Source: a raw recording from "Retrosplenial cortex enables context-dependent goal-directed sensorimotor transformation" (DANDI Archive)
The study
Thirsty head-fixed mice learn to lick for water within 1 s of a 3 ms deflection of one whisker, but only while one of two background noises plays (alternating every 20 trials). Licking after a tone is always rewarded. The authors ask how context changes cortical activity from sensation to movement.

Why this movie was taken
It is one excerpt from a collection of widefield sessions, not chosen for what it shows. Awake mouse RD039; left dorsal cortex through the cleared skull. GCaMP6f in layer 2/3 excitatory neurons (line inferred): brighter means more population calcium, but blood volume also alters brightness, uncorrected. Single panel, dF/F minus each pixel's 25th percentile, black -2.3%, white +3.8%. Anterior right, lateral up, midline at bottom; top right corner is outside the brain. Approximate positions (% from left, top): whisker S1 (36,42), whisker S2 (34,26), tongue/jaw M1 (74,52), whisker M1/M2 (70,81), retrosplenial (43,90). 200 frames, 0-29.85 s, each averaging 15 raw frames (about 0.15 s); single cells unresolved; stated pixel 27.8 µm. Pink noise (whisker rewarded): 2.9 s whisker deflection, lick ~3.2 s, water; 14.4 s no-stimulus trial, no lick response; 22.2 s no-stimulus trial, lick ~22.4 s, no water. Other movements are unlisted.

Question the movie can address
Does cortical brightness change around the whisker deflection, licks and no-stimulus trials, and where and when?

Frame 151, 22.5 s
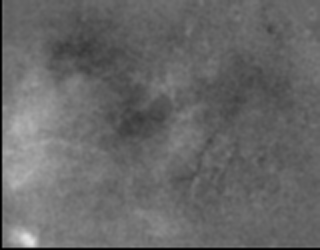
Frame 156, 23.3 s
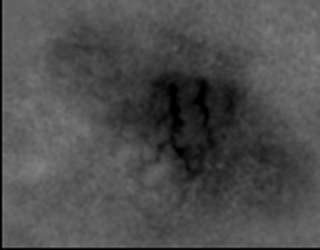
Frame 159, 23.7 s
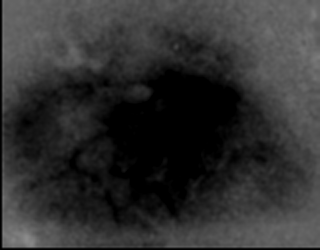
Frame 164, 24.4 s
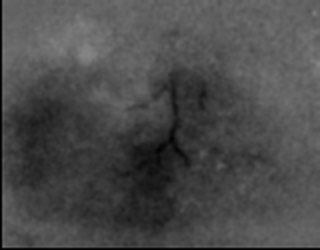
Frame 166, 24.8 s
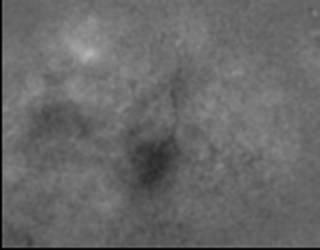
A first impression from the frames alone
Strongest, tissue-wide darkening follows a modest lick event, not the largest calcium-like surge. Frames: the 22.1-22.2 s activity is focal and below about 3%. By 22.9 s one vessel is dark, by 23.3 s two parallel branches, and by 23.7 s most of central cortex passes the lower display limit. The 12.2 s surge exceeds the upper limit over a much wider area, yet only thin vessels darken at 13.2-14.4 s. The first lick (3.1 s) gives an intermediate result: a sharp dark tree with milder tissue darkening. Established: active neurons dilate arterioles and haemoglobin absorbs light, so local coupling alone predicts more darkening after the larger event. Inference: a movement, arousal or blood-pressure component, or falling calcium added to dilation, sets the size. A surge that was itself partly haemodynamic brightening is another option.

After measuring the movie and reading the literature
Deepest cortical dimming follows a small brightening
In one 30-second clip the deepest dimming of the mouse cortex came about 1.5 seconds after a small brightening around a lick, while a brightening more than twice as large was followed by almost none; the dimming looks like extra blood absorbing light, but what set its size was not established.

First, what could not be tested: no haemoglobin channel, pupil, body video or raw frames were available, and the only movement measure, change at the image edge, failed to predict dimming in this movie (r -0.07) and its sibling (+0.06). The trigger is therefore inferred.

The observation holds, as one deepest event in one clip. Central cortex rose +1.42% at 22.2 s, around the unrewarded lick, then fell to at least -2.24% at 23.7 s, with 68% of the brain area below -1%. The floor was reached, so true depth is unknown. The 12.3 s surge, +3.34% and covering 66% of the area above +2%, was followed by no area below -1% at 13.2-15 s. The first lick was intermediate.

Blood is the likely main source after about 23 s. Vessels stand out as dark branches and the patch matches that of another session of this mouse (r 0.91). One GFP mouse, with no calcium reporter, shows dark branches and a patch too. Haemoglobin absorption of fluorescence is established. But diffuse tissue dimmed before the vessels did in this event, the reverse of the other session, so falling calcium probably starts the drop.

Does size mismatch generalise? In 4 of 5 GCaMP movies peak brightness did not rank with dip depth, and 52 pooled peaks gave rho -0.06 to -0.12. RD042 contradicts this, with larger peaks followed by deeper dips (rho -0.76, p 0.007). Overlapping peaks, mixed signals and clipping make this a coarse test, not evidence that coupling is absent. Indeed, in 3 of 4 events here, regions that brightened most dimmed most; the 12.3 s surge reversed that. Shared optical sensitivity could explain either.

Evidence for movement is modest: 9 of 16 proxy onsets in GCaMP movies preceded a dip against about 5 expected, and 2 of 4 in GFP against about 1.2. Lagged correlation is -0.57 in GFP and -0.18 on average in GCaMP. Only 6 of 11 GCaMP licks were followed by a dip. A blood-pressure cause is untested and disfavoured by published silencing experiments on locomotion.

Percentile subtraction cannot make a timed dip, but uncorrected single-wavelength imaging lets blood appear as signal. The sections of the paper read describe no correction and no such event. PMC12119086 already reports behaviour-linked GFP changes from blood, in widefield as well. What remains is one clear example and a caution about post-lick periods in this dataset.

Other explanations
1) Local neurovascular coupling to neural activity, including activity unseen by a layer 2/3 label: about 35% as what drove this dip (it also acts through blood). For: blocks that brightened more dimmed more in 3 of 4 events of this clip (22.2 s rho -0.74, 3.15 s -0.51, 9.6 s -0.43); peak predicts dip in RD042; PMC6893036 reports locomotion-evoked dilation blocked by local silencing. Against: 12.3 s reverses it (rho +0.63), and 4 of 5 GCaMP movies show no peak-dip relation. Shared regional sensitivity could produce the block result.
2) Systemic heart-rate, pressure or breathing component as main cause: about 10%. Nothing recorded; PMC6893036 argues against it for dilation.
3) Falling calcium or neuronal suppression alone: about 10%. Tissue dimmed before vessels here, in its favour for 22.4-22.9 s; vessel-shaped contrast and GFP dips oppose it later.
4) Brain shift: under 5%. Smooth patch without paired edges, outlasting the lick onset by over a second; not excluded by registration.
5) The 12 s surge being mainly falling blood volume: about 10%. Vessel-minus-surround rose from -0.28 to +0.30, but was +0.33 in the quieter 14.5-16.5 s, so it may contribute, not dominate.
Figures overlap and do not sum to 100.

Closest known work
Nearest opened: PMC12119086. Same: behaviour-linked GFP changes, in widefield too, comparable in size to sensor signals and attributed to blood absorption. Differs: two-photon GFP in V1 and ACC rises at locomotion onset and falls to gratings; no licking. PMC8802326 (opened): fidgets and brief twitches drive robust blood-volume changes that can exceed stimulus-evoked ones. PMC5003860 (opened): hyperaemia contaminates fluorescence imaging. PMC4922613 (opened): local and global blood components, the global one correlating with pupil. PMC6893036 (opened): locomotion raises blood volume in limb cortex, blocked by local silencing. PMC11931294 and PMC6493772: abstracts only. What is left as new: only the single-event contrast in this clip; no new principle.

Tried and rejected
Peak versus dip, 52 GCaMP peaks: raw rho -0.06, p 0.66; standardised within movie -0.12, p 0.41; 27 isolated peaks -0.04, p 0.85. By movie: RD039 +0.22, RD039b -0.05, RD042 -0.76 (p 0.007), RD052 -0.12 (-0.80 in its 5 isolated peaks), RD055 -0.07; GFP +0.33. Midline flash as movement measure: main rho -0.33, p 0.39; RD042 -0.71, p 0.02; null or opposite sign in RD052 and RD055. The first report's "vessels, then tissue" order and movement-led title are withdrawn. Vessel contrast at the trough is unusable (clipped). Rigid registration not possible without a static image.
Could processing have made it? Subtracting a per-pixel percentile is a constant offset and cannot create a timed dip. 15-frame averaging and smoothing blur onsets by about 0.15 s. Clipping hides true depth and compresses comparison of deep dips. The uncorrected single wavelength is what lets blood appear as signal. The 30 s excerpt limits events and could have made the mismatch look unusual.

